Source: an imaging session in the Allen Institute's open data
# Less than a millimetre of port travel switches which motor cortex cells accompany a drink

A mouse earned 72 drops of water in half an hour, and the upper layers of its motor cortex met them in two quite different ways. On 54 occasions one set of cells became active as it drank. On the other 18, several of those cells stayed nearly silent, and two otherwise quiet neurons lit up, often for six seconds or more. One mechanical detail predicted the pattern every time: whether the water port had stopped at its usual place or overshot toward the mouth by 0.7–0.8 mm.

The experiment was meant to train a single neuron, and that neuron showed no clear sign of learning. The overshoots were an accident of the apparatus. They reveal how finely the surrounding cells depend on the position of an object at the mouth, or on the movements that this position calls for.

## The circuit and the task

Layer 2/3 of motor cortex lies between sensation and command. In the mouse forelimb system, it is the main target of input from somatosensory cortex, and it excites the deeper neurons that project to the spinal cord (Yamawaki et al., 2021, eLife). Its cells can therefore reflect both what the animal feels and what it does.

Here 25 hand-picked cells were followed 125 µm deep in the primary motor cortex of a five-month-old male mouse. The calcium indicator GCaMP6s was expressed in excitatory neurons and imaged about 19 times a second. Activity is given as the percentage rise in fluorescence above a cell's baseline. The head-fixed mouse sat in a tube, so running was not measured. Licks registered only on contact, and port position is inferred from step counts.

One cell, the conditioned neuron, controlled a motorised water port. Each trial began with the port withdrawing and a tone sounding. The brighter the neuron became above a threshold, the faster the port came back, in steps of 0.685 mm. Nine steps within ten seconds brought it into the reward zone, where a lick released water. The port then stayed in place until the next trial, which waited for the neuron to be quiet. In published work on this task, mice sense the port through a pole that touches their whiskers, and typically raise the conditioned neuron's activity within tens of trials (Daie et al., 2026, bioRxiv preprint).

This mouse did 119 trials in 28 minutes, with 4 minutes of usable rest before and 21 after, the latter with light flashes. Its training history is not recorded, but it licked a median 0.09 s after the port arrived, as a practised animal would. A blue light came on for about 2.5 s between trials, starting 2.2 s after a reward. It was logged as photostimulation, although no light-sensitive protein is on record.

## One extra step changes the cells that accompany drinking

The port kept accepting steps until the rewarded lick. Usually it made exactly nine, a "far stop". When it was moving fast, a tenth step could slip in, typically just 0.04 s before that lick. This made a "near stop", 0.7–0.8 mm closer. Near stops were scattered through the whole session.

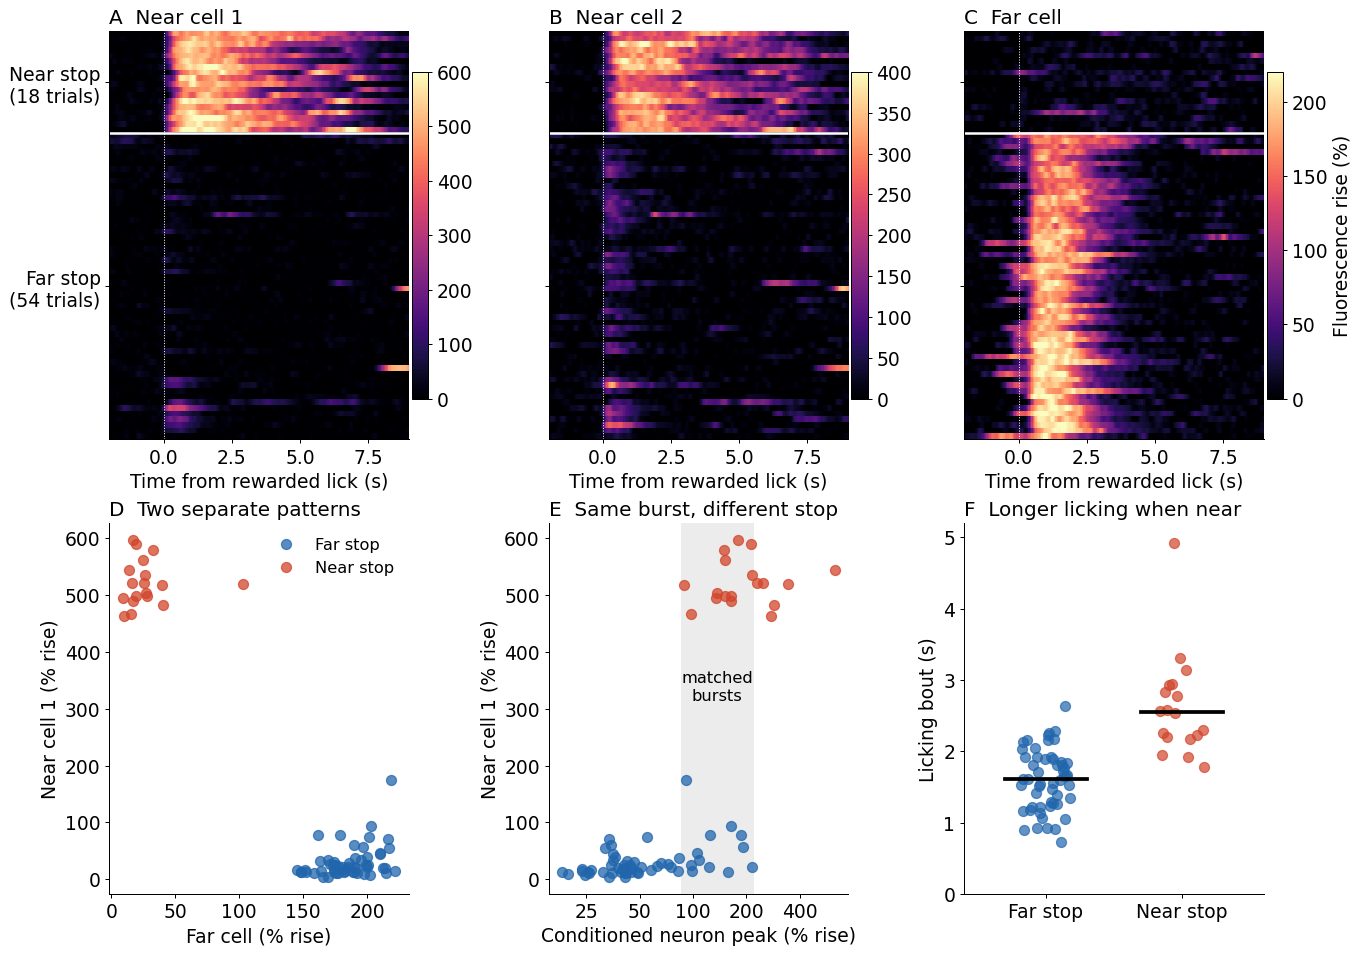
Two "near cells" responded at all 18 near stops (panels A and B). Between 0.5 and 2.5 s after the rewarded lick, the first rose by 521% on average, against 30% at far stops. The second rose by 314%, against 42%. A "far cell" did the reverse, with 185% at far stops and 27% at near stops (C). Any one of these three cells sorted all 72 rewards without error (D).

The switch extended beyond them. Thirteen of the 25 cells distinguished the stops more than shuffled labels allowed, ten favouring far and three near, although five of these differences were small. Even without the three best cells and the conditioned neuron, the rest identified the stop on 71 of 72 held-out trials.

Near stops followed bursts of the conditioned neuron, so that neuron might have driven the near cells directly. The evidence is against this. Among 12 near and 12 far stops preceded by bursts of similar size, the first near cell still gave 528% against 55% (E). It also ignored 23 bursts that came between trials, when the port could not advance. Equally fast approaches that stopped far gave the far pattern.

The glow shared by all cells, a measure of surrounding tissue and general excitation, was the same at both stops (17% and 18%). The brain shifted about 0.4 µm more at near stops, but that difference was gone after three seconds, while the near cells were still bright. Nor are the near cells one neuron counted twice. Their correlation was 0.92 in the task but only 0.23 at rest, and they shared almost no imaging noise.

Behaviour did differ. The mouse licked at nearly the same rate at both stops, a little over eight times a second, for the same water. But contact with the port went on for a median 2.6 s at near stops and 1.6 s at far stops (F). Cells in the tongue and jaw region of motor cortex are known to encode lick direction (Mayrhofer et al., 2019, Neuron), and distance may matter as much. The likeliest explanation is that a closer port changes both what touches the face and how the tongue and jaw must move. The near cells may also suppress the far cell through local inhibitory neurons, but that is a guess. Only two stopping places were sampled, so the circuit may have more than two states.

## The near cells outlast the drink and fade when the port leaves

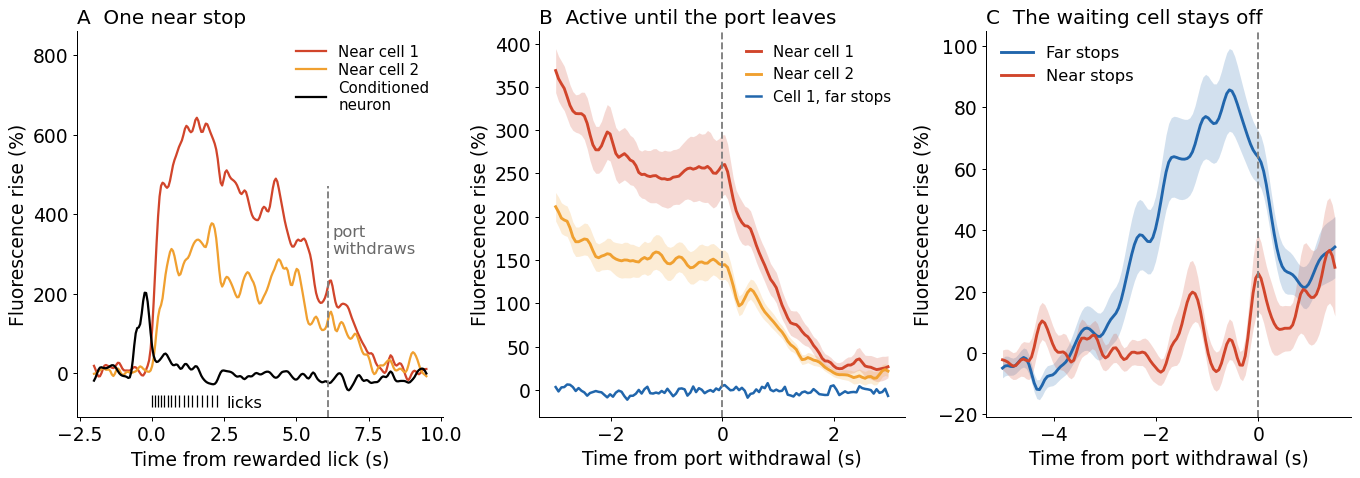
The near cells reached half their peak 0.25–0.29 s after the rewarded lick, and they long outlasted the drink (A). The port remained for 6–8 s. On 14 near stops the tongue did not touch it during at least the last 2.5 s of that stay. Just before withdrawal on those trials, a median 4.3 s after the last lick, both cells still averaged 43% of their level during drinking. That is more than nine times what the slow fading of the indicator would leave, so they had very probably kept firing. The intervening blue light did not excite them at far stops.

Withdrawal ended the activity (B, all 18 near stops). Both signals then decayed with time constants of 1.0–1.2 s, about what is expected of this indicator once spiking stops. The flat average hides much variety. On single trials the cells sagged and surged again, sometimes with fresh licks, and the first ended anywhere from 8% to about 100% of its drinking level.

Another neuron, a "waiting cell", was most active in the gaps between events and fell silent during licking. In the last 1.5 s before withdrawal it had recovered to 73% after far stops, but only to 7% after near stops (C). Longer licking may not be the whole reason. Three to four seconds after the last lick, it averaged 50% at far stops but remained at baseline on the nine near stops that lasted long enough.

Activity that begins when an object arrives and ends when it leaves is most simply explained by continuing input. The lick sensor never reported a contact longer than 0.15 s, so the port was apparently not resting on the wet mouth. The port, or a pole if fitted, could still have pressed on whiskers or fur. Layer 2/3 of whisker sensory cortex gives sustained responses to prolonged touch in running mice (Ayaz et al., 2019, Nature Communications), so a suitable source exists. A held posture, or small mouth movements that the sensor missed, would fit equally well.

## Different cells take over at each of the last steps

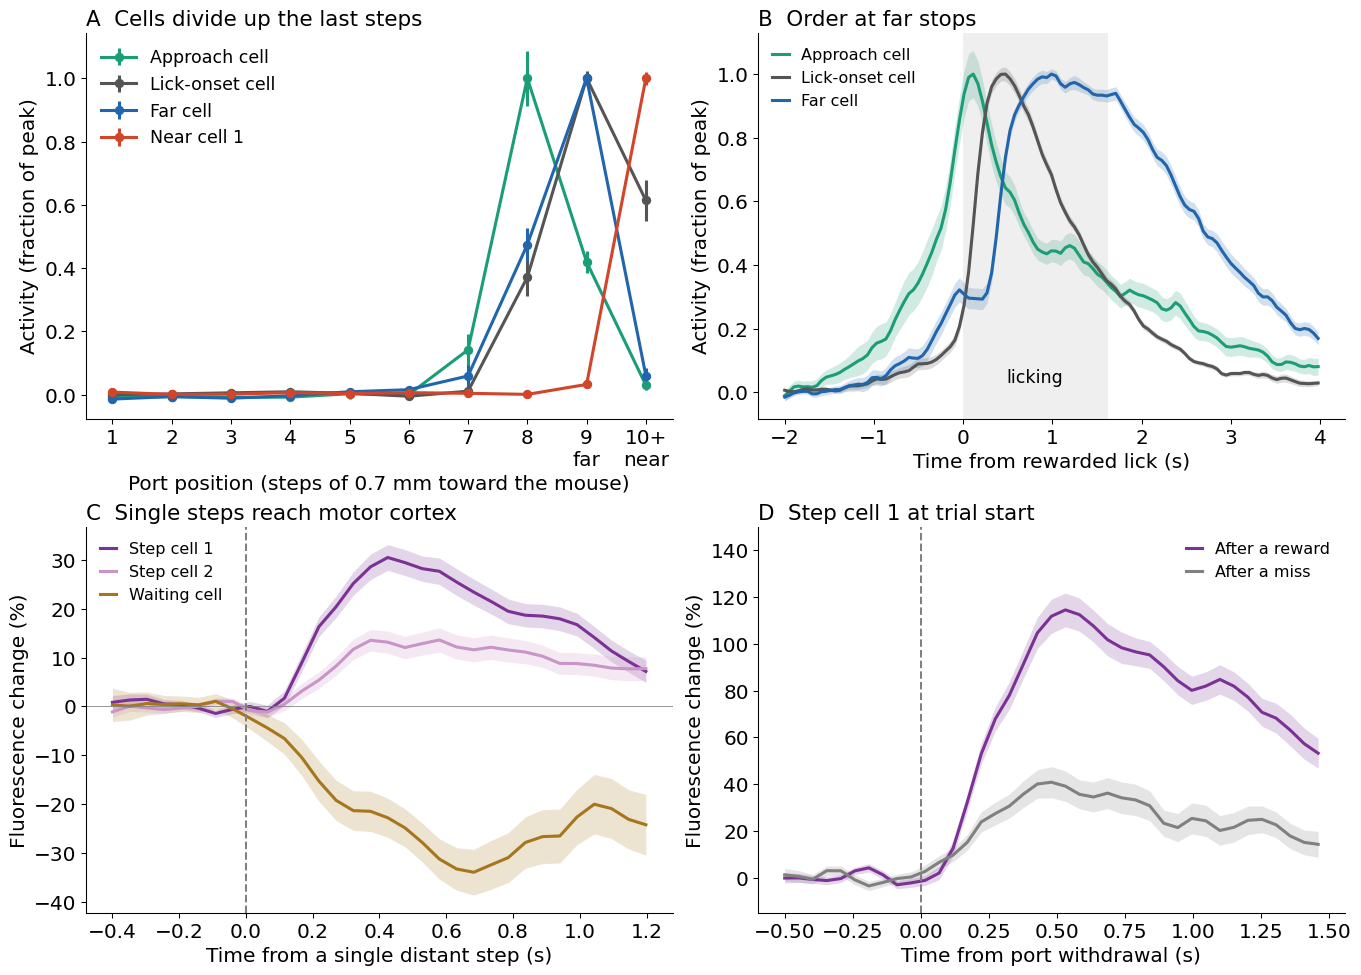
The near and far cells belong to a longer series (A). Over the first six steps, about 4 mm of travel, the cells shown stayed at baseline. An "approach cell" stirred at step seven (23%) and peaked at step eight (161%), the first position at which the tongue ever touched the port. It fell to 67% at step nine and 5% at step ten. The far cell and a "lick-onset cell" peaked at step nine, and the near cells at step ten. Each preferred the same position in odd and even trials, although only steps nine and ten came with water.

Elapsed time does not explain this. More than eight seconds into a trial, the approach cell was at 1% if the port was still distant and at 142% if it stood at step eight. The far cell did not need water. On four of five unrewarded trials in which the mouse licked a port stranded at step eight, it rose by about 150–200%, as it did for a real reward.

At far stops the cells tended to come on in order (B). On average the approach cell reached half its peak 0.26 s before the rewarded lick, the lick-onset cell 0.11 s after it, and the far cell 0.38 s after it. The lick-onset cell responded to all 54 of these rewards, but had faded to 36% of its peak by the last lick. The far cell still held 94%. One marks the start of drinking and the other its continuation. Even when licking began half a second early, the lick-onset cell's main rise waited for the rewarded lick.

This order is not a fixed chain in which each cell triggers the next. It held on 35 of the 54 far stops; the far cell often came on early when the port lingered at step eight. At near stops the port rushed past that step, the approach cell barely responded, and the lick-onset cell still came on at its usual time. At far stops, the longer the port lingered, the more active the approach cell became (rank correlation 0.74), especially with early licks. A plausible reading is that it accompanies long reaches of the tongue toward a barely attainable target. The series may therefore reflect a sequence of actions as much as a map of distance.

## Three cells register single steps of the distant port

While the port was still out of reach, other cells followed its movements (C). Across 304 well-separated steps, two "step cells" rose by 27% and 12%, beginning about 0.15 s after the step. The waiting cell dropped by 25 percentage points, nearly half its ongoing activity. The stronger step cell responded much less to steps seven and eight (6%), just where the approach cell took over.

Both step cells also responded at the start of a trial, which could pass for a response to the tone. Yet the tone was always the same and the response was not. The stronger cell rose by 98% after a rewarded trial and 33% after a miss (D), and the weaker by 45% and 4%. The stronger cell had begun to rise by the time the tone sounded, 0.18 s into the withdrawal.

The port withdraws from closer in after a reward, but distance explains only part of this. After misses, the stronger cell's response grew modestly with the distance withdrawn (rank correlation 0.33) and the weaker cell's not at all. Both jumped between a miss at step eight and a reward at step nine, from 43% to 93% and from 6% to 42%, and grew no further at step ten. These cells probably respond to port movement, through touch, sound or a small reaction by the mouse. A recent drink, or a port within easy reach, seems to amplify the response. Either way, news of the port's steps reached this cortex within a fraction of a second.

## The conditioned neuron showed no clear learning

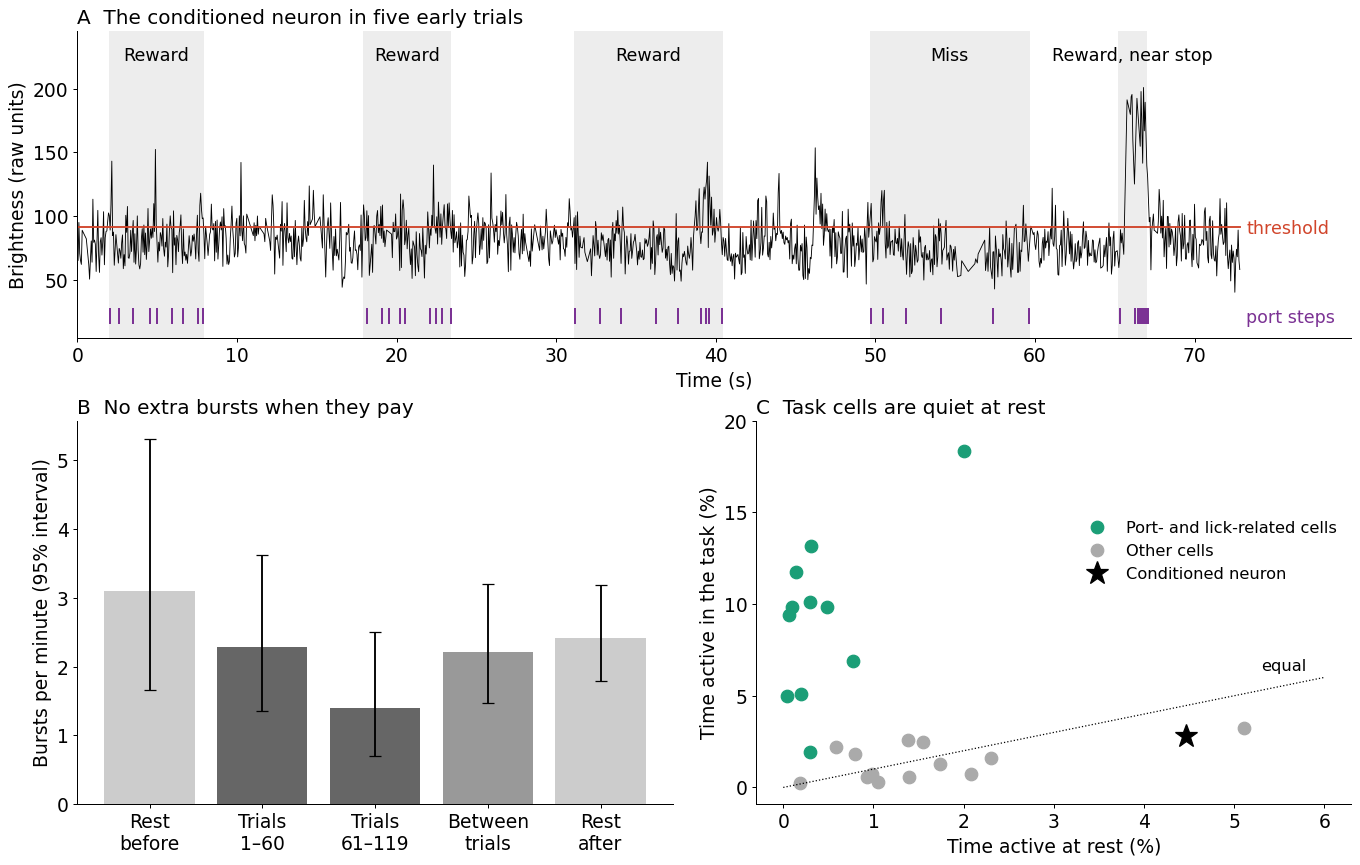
The conditioned neuron produced 57 bursts during the task, counting rises of at least 80%. They came at 1.8 per minute while they could move the port and 2.2 per minute between trials (p = 0.5). At rest the rates were 3.1 before the task and 2.4 after it. Within trials, the rate went from 2.3 per minute in the first half of the session to 1.4 in the second, a change within chance (B). The counts are small enough to hide a modest change.

Daie and colleagues report roughly doubled activity within 40 trials. Here mean activity went from 16% in the first 20 trials to 13% in the next 20. Activity just before reward rose meanwhile from 38% to 64%, which a raised threshold could explain, but showed no trend over the whole session.

Bursts worked when they came: 32 of the 33 trials that reached burst level were rewarded. But 40 of the 72 rewards came without a burst, and 25 did so even when rises of 50% were counted. The threshold initially sat within the frame-to-frame noise of the signal (A). The first step usually came at once, and the port crept forward about every 2.5 s when the signal stayed below threshold. Even on misses it nearly always made five to eight of the nine steps.

Success fell as the threshold was raised, from 13 of the first 15 trials to 38 of the next 60 and 21 of the last 44. The neuron's baseline brightness crept up by about 11%, which offset part of the change. That could be more low-level firing, but it could equally be optical drift. The signal also flickered after port movements, and dipped at the start of licking, faster than the indicator can fade. Some of the control signal was therefore probably tissue movement.

A reasonable guess is that the mouse had little to gain from finding this neuron. Waiting paid on nearly half of the trials without a burst, and rewards earned by noise give no information about which cell matters.

## The cells that follow the task are nearly silent at rest

Eleven cells had clear responses to the port or to licking. They were active, meaning more than 70% above baseline, for a median 9.8% of the task but only 0.3% of rest (C). The 13 other neighbours were active for 1.3% of the task and 1.4% of rest. At rest, then, the task cells were the quieter group (p = 0.001), and they were as quiet after the session as before it.

The conditioned neuron belonged with the bystanders. It was the second most active cell at rest (4.5% of the time) and no more active in the task (2.8%). This fits the published practice of choosing an active neuron with weak task responses. Hand-picking cells that were visibly active in either setting could itself create the contrast between groups. Still, spontaneous activity can be a poor guide to a neuron's role. The task cells may sit below firing threshold until a specific input arrives.

## Over half an hour, one licking response grew

The drinking responses did not habituate. Between the first and last thirds of the far stops, the lick-onset cell's response grew by 35% (rank correlation with trial order 0.80). Licking bouts grew no longer, and the trend was present before the water drop was enlarged for the last 17 trials. The far cell's response grew by 22%, but largely because its baseline dimmed; its brightness during drinking rose only 4%. The near cells showed no reliable change.

The weaker step cell went the other way. Its response to withdrawal after far stops fell from 67% to 25%, while its response to single steps changed little.

Changes of opposite sign argue against a uniform change in brightness. They might reflect altered synaptic drive, or a gradual change in how the mouse moved. But the image drifted by about 2 µm in step with the growth, and drift can favour some cells over others, so this is the least secure finding.

## What the session suggests

In this one mouse, a small sample of upper motor cortex followed the port in detail. Some cells registered its distant steps, and others preferred different, overlapping parts of its last 2 mm of travel. Whether they signal touch or movement remains open. Placing the port at chosen distances, with and without whiskers, while tracking the tongue would separate the two.

The session also shows how a brain-computer interface can create an apparent link between neurons. A burst in one cell sped up the port, the port overshot, and a third of the recorded cells changed their activity markedly. Seen without the port's position, this would look like one neuron recruiting its neighbours at the moment of reward. The influence most probably ran out through the machine and back in through the animal's senses.

